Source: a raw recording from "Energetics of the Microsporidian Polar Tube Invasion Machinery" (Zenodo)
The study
The authors film live spores of the microsporidian Anncaliia algerae in a polar tube firing (germination) assay. The medium contains 0, 0.5, 1, 2, 3 or 4% methylcellulose, a thickener that raises its viscosity; 0% is the control. The paper concerns the energetics of the polar tube, the parasite's invasion machinery.

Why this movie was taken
It is one recording of many, Spore 2 of the 0.5% condition, collected so that individual spores can be compared across viscosities. It has one greyscale channel of high-speed transmitted light (exact contrast method uncertain) and no fluorescent marker; brightness reflects refraction and focus. There are 181 frames, 7.59 ms apart (about 132 per second), covering 0 to 1.37 s, with even spacing assumed. The field is 37.7 by 60.1 µm at 0.1524 µm per pixel. Time 0 is only the clip start; the germination trigger, its timing and the temperature are unknown. The authors cropped the clip in space and time around one spore, but other spores and their tubes may be in view, and the record does not say which spore is the target. Frames were lightly smoothed, and a fixed contrast curve boosts faint detail.

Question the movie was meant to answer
What, if anything, do the spore and its polar tube do in 0.5% methylcellulose, when, how fast and over what distance?

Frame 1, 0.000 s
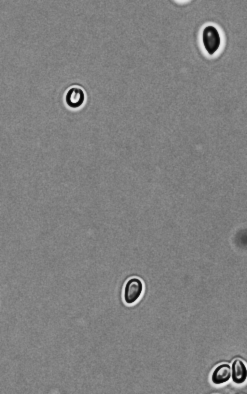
Each compact oval body is an *Anncaliia algerae* spore, a dormant parasite cell about 4 µm long inside a stiff wall of protein and chitin. From other work, the spore holds a long polar tube coiled around its infectious contents (sporoplasm and nuclei), anchored at the thin-walled apex, with a membranous polaroplast in front and a posterior vacuole behind. Germination is thought to raise internal pressure, probably by osmotic water influx. The wall gives way at the apex, and the tube everts like a turned-out sleeve, growing at its tip to many times the spore's length within about a second or less. The sporoplasm then travels through it, normally into a host cell. Methylcellulose raises the drag outside, so tube speed and length here, compared with the control, probe the energy cost of firing.

For now the spores in focus appear unfired: none has a visible tube, and all keep smooth, closed, strongly refracting outlines. The isolated spore in the lower half has a paler interior than its rim, but focus and tilt also alter this, so it cannot separate primed from resting spores. Neither the coils nor the internal pressure can be read directly, and a tube out of focus could be missed.

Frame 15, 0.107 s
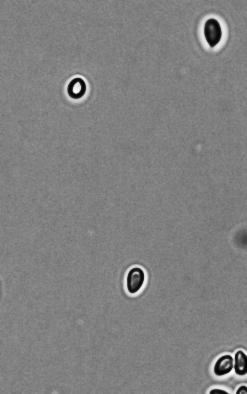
No spore visibly fires during this interval; they are being carried passively through the medium. All the spores in focus move the same way with closed outlines and no emerging tube. The isolated lower spore travels about 1.6 µm, the paired spores and the rounder upper-left one about 1.3 µm, and the pointed upper one about 1 µm, or roughly 10-15 µm/s. The unequal speeds suggest fluid flow, with spores at different depths, rather than stage drift alone. Microsporidian spores have no flagella or other motility, so this is not swimming.

The upper-left spore's notched bright centre becomes a simple oval, and the isolated spore's interior darkens slightly. Small shifts in depth or tilt probably explain both, so neither is evidence of polaroplast swelling or tube release. Tubes in other work extend at around 100 µm/s or more, so an in-focus firing would probably have shown several micrometres of tube by now. Internal pressure could still be rising unseen behind the rigid wall.

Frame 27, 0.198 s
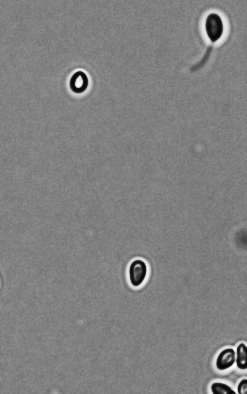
The pointed upper spore has germinated and is driving its polar tube out through its narrow pole, which identifies that pole as the apex. The tube first shows as a trace at about 0.122 s, reaches roughly 1.3 µm by 0.137 s, 3.5 µm by 0.167 s and 5.7 µm by 0.198 s. That is about 70 µm/s in projection, fairly steady, and an underestimate if the tube tilts in depth.

The proximal stretch roughly keeps its line while new tube appears beyond it and curves, which fits eversion at the tip, although the everting membrane is not resolved. The curve may come from helical growth or flow.

The spore body does not visibly shrink or recoil, and drifts about 0.9 µm with its neighbours. A real tube is only about 0.1 µm wide (its broader appearance here is optical blur), so this length contains little volume, and pressure in a stiff wall could drive it without visible collapse. No sporoplasm has appeared, and the other spores remain closed.

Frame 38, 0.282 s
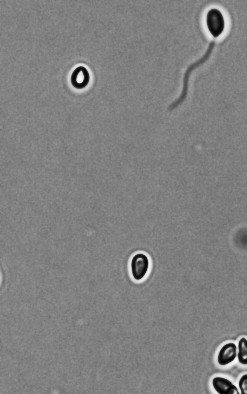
The firing spore keeps everting its polar tube, more than doubling its visible length from about 5.7 to 13 µm, roughly three spore lengths. Projected growth averages about 90 µm/s. It is near 65-70 µm/s at first and probably over 100 µm/s after about 0.25 s, so the drive is not visibly running down. However, a tube swinging into the focal plane could mimic acceleration.

The tip has turned first one way, then the other. The bend formed near the old tip persists at about the same distance from the spore while new tube appears beyond it. This strengthens the case for tip eversion over a rod pushed out from its base, which would carry that bend outward. The alternating bends suggest a helical path seen in projection, though drag-induced buckling remains possible.

The spore body shows no measurable shrinkage, and no sporoplasm is visible. Spore and tube drift together by about 0.7 µm, while the other spores stay closed.

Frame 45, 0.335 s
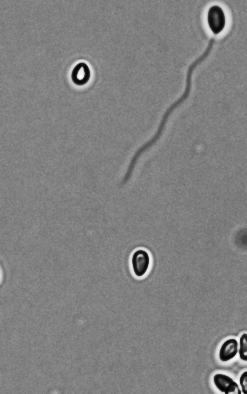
The firing spore has entered the fast phase of eversion: its polar tube doubles from about 13 to 27 µm, more than six spore lengths, in 53 ms. The tip advances at roughly 160 µm/s at first and climbs to about 270-300 µm/s by 0.304 s, then holds near there. Speeding up while the tube lengthens argues against a drive being drained or overwhelmed by drag so far. Such a large, steady gain in a tube that stays in focus makes true acceleration likelier than the focal swing considered before, though the slow start may still include some tilt.

The older bends hold their distance from the spore while new ones form beyond them, which again fits tip eversion. Their fairly even spacing, about 7-8 µm per wave, favours a helical path over irregular buckling.

The spore drifts about 0.5 µm with its neighbours, with no distinct recoil or shrinkage. No sporoplasm is visible, and the other spores remain closed.

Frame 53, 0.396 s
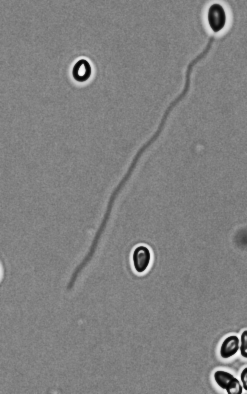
The firing spore passes its fastest eversion and begins to slow, though its polar tube still grows from about 27 to 46 µm, some eleven spore lengths. The tip advances at roughly 350 µm/s until about 0.365 s, falls to about 260 µm/s, and covers only the equivalent of about 170 µm/s in the last step. That final value rests on one frame pair, but the decline before it spans several frames. Probable causes are falling drive pressure, growing internal friction as uneverted tube and fluid slide through a longer sleeve, or a dwindling supply of coiled tube. Tilt out of the focal plane could exaggerate the slowing. These frames cannot separate the causes.

The older bends stay near their original distances from the spore, again favouring tip eversion. The newest stretch is straighter, with a wave nearer 13 µm than 7-8 µm, so the helix, if it is one, is not uniform.

The spore does not measurably shrink, no sporoplasm is visible, and the other spores remain closed.

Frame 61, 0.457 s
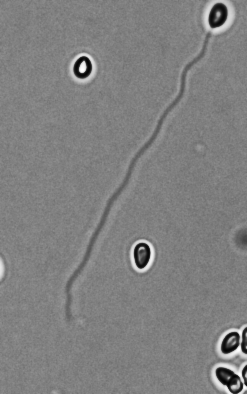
The firing spore is nearing the end of eversion. Its polar tube still lengthens, but only from about 46 to 51-52 µm, at roughly 90 µm/s on average, against some 350 µm/s at the peak. Growth almost pauses near 0.40-0.41 s, at about 40 µm/s, then settles near 100 µm/s, so the slowing was real but not a final stop. Falling pressure, longer internal friction and a nearly spent coil all remain possible; a faint tip leaving focus may exaggerate the slowing.

The tip also changes direction, leaving a distinct kink with new tube beyond it. The older bends now shift outward from the spore by about 1-2 µm, so slight straightening or sliding of the shaft probably accounts for part of the advance, with eversion supplying most of it.

After about 0.434 s the spore pivots by very roughly 20°, perhaps under torque from the tube; it turns about a point within its body, so the tube exit moves too. Its interior is turning paler, which began before the pivot, while the closed spores stay unchanged. Dense contents may therefore be leaving the spore for the tube, although tilt in depth could contribute. No sporoplasm is visible, and the other spores stay closed.

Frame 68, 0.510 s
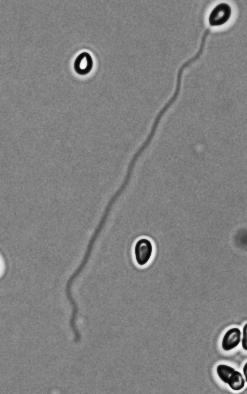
The firing spore completes its slow phase of eversion, and elongation then almost halts. Its polar tube adds about 4 µm for a contour of roughly 55-56 µm, but nearly all of this comes before about 0.495 s, at some 90-95 µm/s; afterwards the gain falls to about 15-20 µm/s or less. The sharp kink stays the same distance from the spore while the stretch beyond it grows from about 5 to 9 µm, so this gain comes from tip eversion and not the shaft sliding suspected last time.

Once growth stalls, the tip stops advancing outward and the end folds into tight bends, about 5 µm per wave. Some of this bending appears in tube already laid down, so the soft end is probably buckling against drag or swinging as it twists. This makes a single fixed helix less likely. Tight bends turning in depth could hide a little length.

The spore pivots roughly another 20-25° without visible shrinkage, perhaps because the tube exerts torque on it. Its interior becomes paler again while the closed spores do not, as expected if contents are moving into the tube, though tilt is not excluded. No sporoplasm is visible at the tip, so delivery remains unproven, and the other spores stay closed.

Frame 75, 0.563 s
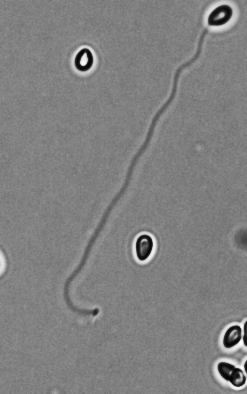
The firing spore's polar tube has almost stopped gaining visible length and is now reorganising at its far end, so eversion has stalled, finished or continued out of focus. The end stays at about the same reach until roughly 0.548 s. The first bend beyond the kink swings sideways by about 3 µm, making a smooth hook, and by 0.548 s a compact dark node marks that corner. The kink-to-node stretch lengthens from about 3 to 6-7 µm while the segment beyond thins and shortens to a faint remnant, cutting the visible contour to roughly 53-54 µm.

The soft terminal segment may be turning along the viewing axis, which would darken the corner and hide the rest. Alternatively, the node may be cargo or fluid moving distally and stiffening tube behind it. True retraction is less likely, since the node moves outward along the tube. No expanding sporoplasm is visible.

The spore pivots roughly another 10-15° without clear shrinkage; the others stay closed.

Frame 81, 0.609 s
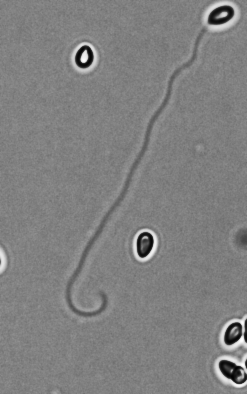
The firing spore's polar tube swings its distal end through the viewing axis and curls it into a smooth hook, so last interval's shortening was not true retraction. The dark node leads the visible end outward along the arc until about 0.578 s, then is nearly gone at 0.586 s and absent by 0.594 s, leaving ordinary-looking tube. Beyond the kink, the visible stretch grows from about 7 to 11 µm, then holds from 0.594 s with a faint end. The contour of roughly 57 µm barely exceeds the 56 µm seen before the apparent shortening.

That near-match favours hidden tube swinging back into focus, the node having been tube seen nearly end-on. Dense cargo or fluid bending the soft end, or a last short burst of eversion, remains possible. No expanding sporoplasm follows the node, so delivery is still undemonstrated.

The kink keeps its distance from the spore, which pivots only about another 10° without clear shrinkage, so motion at its base is fading. The spore's interior keeps clearing while the closed spores stay as dark as before, which suggests that it, rather than the focus, is changing. The other spores stay closed.

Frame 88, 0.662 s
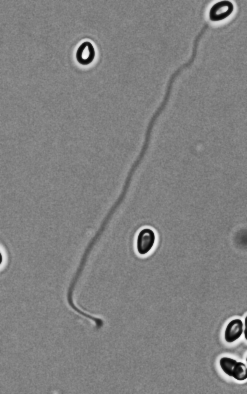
The firing spore's polar tube is not measurably everting; its free end is swinging again, and the hook opens into a nearly straight stretch. A compact dark node reappears at the visible end at about 0.617 s, is distinct by 0.624 s, and sweeps outward at roughly 100 µm/s, slowing to about 60 µm/s. Meanwhile the visible length beyond the kink falls from about 11 to 6-7 µm, and that stretch becomes thin and bright-edged, as if leaving the focal plane.

Because a similar node came and went earlier, the likeliest reading is that the soft terminal tube has turned end-on again, perhaps twisting or whipping as residual pressure and stress relax. Early sporoplasm emergence remains possible: the node is about 1.2 µm across, looks slightly broader by 0.662 s, and has persisted for about 45 ms. Continued swelling would support delivery; disappearance would support end-on tube.

The older bends hold, and the spore turns back by only about 10°. Its interior pales faster than at any time so far, although the pivoting has nearly ended and the closed spores have not changed. This strengthens the idea that dense contents are leaving the spore for the tube, although tilt or a change in the spore's depth is still possible. The other spores stay closed and drift together.

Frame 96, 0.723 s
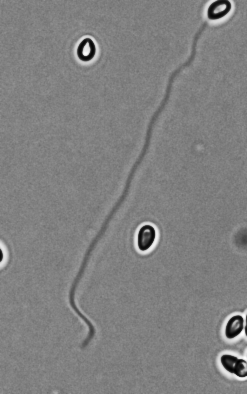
The firing spore's soft distal tube swings back into view, with little clear net eversion, and the dark node resolves into ordinary tube. The node stretches at about 0.670 s. A faint tail then extends from it, turning back across the tube's axis, and by 0.700 s the node is a simple bend with about 3 µm of tube beyond it. After that the shape changes little. The node's disappearance without swelling favours end-on tube over emerging sporoplasm, so delivery is still undemonstrated.

The stretch beyond the kink recovers from 6-7 to about 9 µm, still short of the 11 µm seen earlier, so hidden tube returning to focus is enough to explain the gain. A little late eversion remains possible. The kink's outer edge sits roughly 0.6 µm farther from the spore, probably because the hook is reshaping as residual stress relaxes.

The older bends persist, and the spore no longer pivots measurably. Its far end now reaches the edge of the recorded field, so shrinkage can no longer be judged. The visible interior stays pale. The other spores stay closed, drifting with it by about 0.5 µm.

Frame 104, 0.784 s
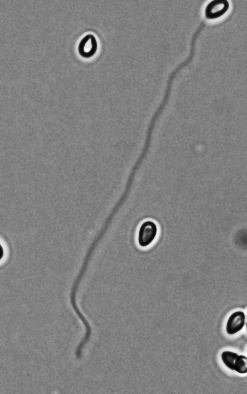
The firing spore's polar tube is slowly relaxing its distal hook and still gaining a little length. Its bend beyond the kink moves about 0.6 µm inward toward the tube's long axis, while the end creeps roughly 1.6 µm outward at a fairly steady 20-25 µm/s, much slower than the earlier whipping. Unbending supplies only part of this reach. The kink keeps its distance from the spore, while the visible contour grows by about 1 µm, mostly in the terminal stretch, which lengthens from about 3 to 4.5 µm. That gain may be slow late eversion, stretching of a filled tube, or hidden tube returning to focus.

Elastic recovery of the soft end against viscous drag probably explains the slow, smooth unbending. The end is slightly darker but does not swell, so sporoplasm delivery remains undemonstrated.

The unfired spores drift together by about 0.6 µm, but the fired spore moves only about 0.4 µm, in a different direction toward its tube's side. Its tube spans fluid that may move at other speeds, or its far part may touch a surface. Part of its body lies beyond the recorded field.

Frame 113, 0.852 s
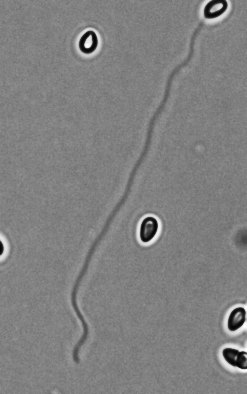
The firing spore's polar tube continues its slow relaxation, while its free end gains a little visible length. The bend beyond the kink moves about another 0.4 µm inward, and the end reaches some 0.7 µm farther out. This is about 10 µm/s, roughly half the previous rate, as expected if stored elastic stress or residual pressure is decaying against viscous drag.

Unbending alone does not explain this advance: the kink keeps its distance from the spore and the contour grows by about 0.4 µm, all of it at the far end, where the last micrometre or so now curls back the other way. Tube beyond the kink therefore approaches the earlier 11 µm maximum, so hidden tube turning back into focus is enough, although a trickle of late eversion is possible.

The end stays narrow, so sporoplasm delivery remains undemonstrated. The fired spore again barely shifts, toward its tube's side, while the closed spores drift together by about 0.6 µm. Fluid moving at a different speed along the long tube, or contact of the tube with a surface, could hold it back.

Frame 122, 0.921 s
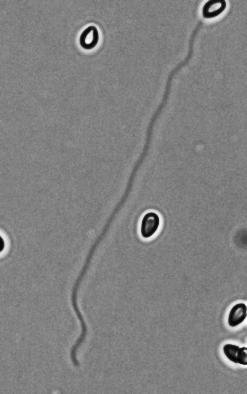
The firing spore's polar tube is slowing further, with only its soft distal end visibly relaxing. The bend beyond the kink moves a further 0.3 µm inward. The end creeps about 0.4-0.5 µm outward, roughly 6-7 µm/s and below the previous rate, which fits elastic stress decaying in a viscous medium. The terminal stretch lengthens only slightly and its back-curl becomes more marked. Late eversion of a few tenths of a micrometre cannot be separated from hidden tube turning into focus. The older bends persist and the tip does not swell, so sporoplasm delivery remains undemonstrated.

The spore's interior has stayed pale, with little further change, while the closed spores remain dark. Whatever left the spore had probably done so mostly by about 0.85 s, although the recorded field cuts off part of its body and its volume cannot be judged.

The closed spores drift together by about 0.6-0.75 µm, while the fired spore moves only about 0.2-0.3 µm. Probably the tube spans differently moving fluid or touches a surface, though no attachment is visible.

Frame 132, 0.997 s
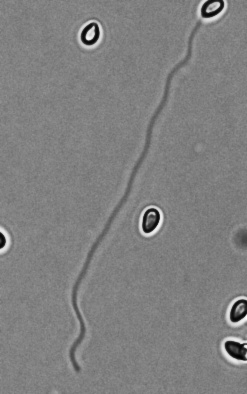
The fired spore's polar tube is still gaining visible length at its tip. The end advances about 0.8-1 µm, averaging 10-13 µm/s, instead of slowing again, so a simple elastic decay no longer fits.

Unbending explains little of this. The bend beyond the kink moves only about 0.2 µm inward, while the stretch beyond it lengthens by roughly 1 µm, most of it around 0.94-0.96 s, and its back-curled end becomes a longer, distinct limb. Tube beyond the kink is now about 13 µm, above the earlier 11 µm maximum, for a total contour near 60 µm. Slow residual eversion therefore becomes more plausible, probably driven by leftover pressure, although a tip that was never wholly in focus could still supply the gain.

The tip does not swell, leaving sporoplasm delivery undemonstrated, and the spore's size cannot be judged because its far end lies outside the recorded field. From about 0.95 s the closed spores also change tone together, so focus or depth is shifting and spore tone becomes weaker evidence. The closed spores drift about 0.6-0.75 µm, the fired spore only 0.3 µm.

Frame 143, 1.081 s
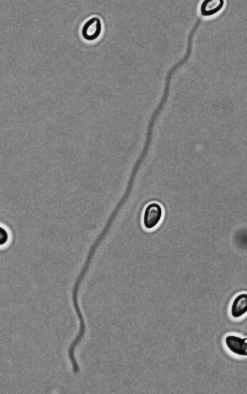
The fired spore's polar tube has almost stopped gaining length, so the advance seen last interval was brief and did not become sustained eversion. The tip stays at nearly the same reach and shifts only about 0.3 µm sideways, while the last limb holds near 3 µm. Total contour therefore remains near 60 µm, about fourteen spore lengths. Either the coil is spent or residual pressure no longer overcomes friction; a stationary tip cannot distinguish these. In other work, elongation is followed by a static phase before cargo emerges [PMC10381864], so a static tube need not be an inactive one.

The older bends and the kink keep their distances from the spore, so the wavy shape is now probably close to the tube's stable deployed form. The extreme end becomes a slightly darker, knob-like spot from about 1.05 s. This could be early sporoplasm or cargo at the opening, but earlier dark nodes proved transient, and without clear swelling the likelier reading is tube tilting in depth.

Much of the spore is now outside the recorded field, so its size cannot be followed. Its tube exit moves about 0.3-0.5 µm, while the closed spores drift about 0.8 µm.

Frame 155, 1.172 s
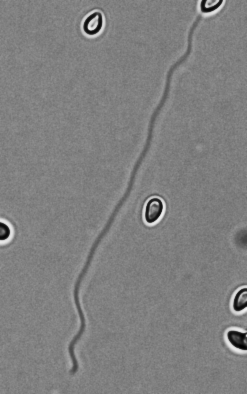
The fired spore's polar tube is adding little, if any, length, and the main change is at its soft end. There, the last micrometre or so begins a new bend in the opposite direction. The tip shifts about 0.6 µm sideways, mostly after 1.126 s, while its reach barely changes. The dark knob from the last note becomes this small hook without swelling, which favours tube turning in depth over emerging sporoplasm, so delivery remains undemonstrated.

The spore moves about 0.4-0.5 µm away from the nearly stationary tip, and the shaft between them follows by progressively less. Slight straightening of the tube or a last trace of eversion could accommodate this, so a completely spent coil is not proven. The closed spores travel about 0.8-0.9 µm in roughly the same direction. The far end of the tube probably lies in slower fluid or touches a surface, partly restraining the spore. The persistent older bends suggest a stable deployed shaft, and no other spore fires.

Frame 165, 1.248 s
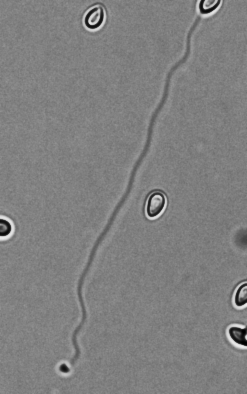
The fired spore is probably delivering its sporoplasm, about 1.1 s after firing began. The tube's end pushes a faint limb sideways by 1.225 s. A dense body appears beyond it at 1.233 s and rounds up to roughly 1.5 µm with a strong refractive halo by 1.248 s. Earlier dark nodes lacked that halo and resolved into bent tube, so cargo is now the likelier reading. Its nuclei and membrane are not visible, and its abrupt appearance could partly reflect arrival in focus.

As the body emerges, the tube's distal bends move about 1-2 µm back toward the spore, which itself barely shifts, so the tube probably shortens slightly as pressure or cargo leaves it. The last several micrometres of tube also fade abruptly within about two frames, while the middle of the shaft keeps its contrast. The closed spores drift out of focus only gradually, so this local step is better explained by emptying than by focus, though local tilt remains possible. In other work on this species, the tube shortens rapidly once the sporoplasm is released [PMC10468886]. The earlier plateau was therefore probably a cargo-transit phase and not simply mechanical rest. The other spores remain closed.

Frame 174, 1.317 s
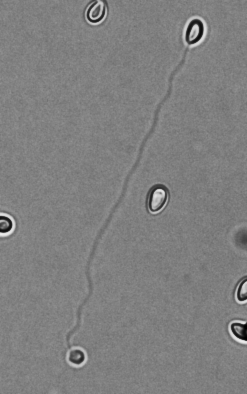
The fired spore has very probably delivered its sporoplasm, and the emptied polar tube now shortens. The dense body at the tip passes through curled and two-lobed shapes until about 1.279 s, then rounds by 1.294 s and grows from about 1.5 to 2.3 µm. This fits a squeezed, membrane-bound cell emerging and relaxing into a sphere, making mere arrival in focus less likely. Its nuclei remain unresolved.

As this happens the tube's contrast roughly halves, and the loss sweeps from near the spore toward the tip between about 1.255 and 1.276 s, at very roughly 1 mm/s. That order fits the rear of the cargo column passing down the tube; the gradual focus drift of the closed spores cannot produce it. In another microsporidian, emptied tubes are narrower and thicker-walled than cargo-filled ones [PMC10931468].

The tube meanwhile pulls its ends together, slowly at first and much faster from about 1.27 s, cutting the base-to-tip span from about 56 to 49 µm. The spore moves some 5 µm toward the tip, against the other spores' drift, initially at over 100 µm/s and then more slowly; the sporoplasm moves about 2.5 µm back. Tilt alone would need about 25 µm of depth, yet both ends stay in view. Recoil of stretched walls is a likely cause. The spore tumbles as it is pulled; the others stay closed.

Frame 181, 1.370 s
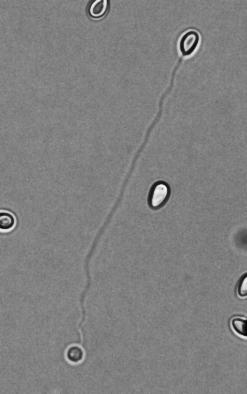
The fired spore's polar tube is still shortening, now more slowly, after its sporoplasm very probably left. Its base-to-tip span falls from about 49 to 46.5 µm, and the spore moves some 2 µm tipward, slowing from very roughly 50 to 20 µm/s. The shaft does not become clearly wavier as its ends approach, so the tube itself is probably contracting: its contour of roughly 48-50 µm is well below the earlier 60 µm. Elastic wall recoil against viscous drag fits this slowing, though unresolved fine coiling remains possible.

The sporoplasm stays round at about 2.3 µm and joined to the tube by a thin, faint end, so its expansion appears complete. It shifts only about 0.5 µm, close to the background drift, and the spore now does most of the moving. Detachment, and survival without a host cell, are not shown.

The spore, now wholly back in the recorded field, first swings sideways and then partly back. Its outline is slightly smaller than before firing, by no more than about 10%, but the focus has shifted for every spore, so this is no proof of shrinkage and there is no clear collapse. Every other spore stays closed, so one firing spans the clip: fast eversion, plateau, probable delivery, then shortening.

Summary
An *Anncaliia algerae* spore is a walled parasite cell that, from other work, infects by everting a coiled polar tube under internal pressure and passing its sporoplasm through it. Here, one spore fired from its narrow pole at about 0.122 s. Older bends kept their distance from the spore while new tube appeared beyond them, which supports growth by eversion at the tip. Extension began near 70 µm/s, peaked around 350 µm/s by 0.365 s, fell to about 90 µm/s after 0.4 s and almost halted at about 0.495 s. The soft end then bent, swung and relaxed, and the tube crept by a few micrometres more to about 60 µm of contour by 0.997 s. The fired spore's interior turned pale from the fast phase until about 0.85 s while closed spores stayed dark, perhaps because contents were leaving it.

At 1.233 s a dense body appeared at the tip and rounded to about 2.3 µm, very probably the sporoplasm. Within about 40 ms the tube lost contrast in a wave running from the spore toward the tip, as expected if the cargo column passed out. The tube then shortened to roughly 48-50 µm, pulling the spore toward its tip. The spore wall showed no collapse when in view, but part of the spore lay outside the field from about 0.67 to 1.28 s. The other spores in view stayed closed and drifted with the medium.

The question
The movie answers the descriptive question clearly for one spore. In 0.5% methylcellulose, its tube reached about 46 µm by 0.396 s, within 0.28 s of appearing, and about 60 µm by 0.997 s, roughly fourteen spore lengths. The unfired state at 0.000 s, the long tube at 0.396 s, the swinging end at 0.662 s, the near-maximum tube at 0.997 s and the round body at 1.370 s show the sequence. Elongation, stasis and shortening after cargo emergence match the phases reported for other microsporidian firings [PMC10931468]. Speeds and lengths are projected, so tilt could lower them. Delivery is very probable, but the nuclei and membrane are unresolved. The effect of viscosity, the energy cost and the delay from the trigger are unanswered, because one spore offers no control and the trigger time is unknown.

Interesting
1. The cargo emerged about 0.75 s after eversion stalled, yet the wave of emptying crossed most of the tube in about 20 ms, very roughly 1 mm/s. The final release therefore looks abrupt, and a late pressure step or opening at the tip, rather than transit along the tube alone, may set the delay. The delay and the wave are clear here, but the cause is uncertain. Fluorescently labelled nuclei filmed at high speed would show when cargo moves.

2. The tube lost about 20% of its contour as the sporoplasm left, and pulled the spore against the other spores' drift. The walls may be stretched by pressure or cargo and then recoil; in another microsporidian, emptied tubes are narrower with thicker walls [PMC10931468]. I am fairly confident of the shortening and less so of the mechanism. Three-dimensional imaging of tube length and diameter, with a tube-wall label, could separate recoil from fine coiling.

3. If spherical, the emerged body occupies about 6 µm³, roughly 40% of the spore's approximate 15 µm³ outer volume, yet the spore's outline fell by no more than about 10%, a difference that a focus shift could produce. Water entry or posterior vacuole expansion may replace lost contents, or the sporoplasm may swell outside. The estimate is rough and the cause is a guess. Vacuole and membrane dyes, with altered medium osmolarity, could test it.

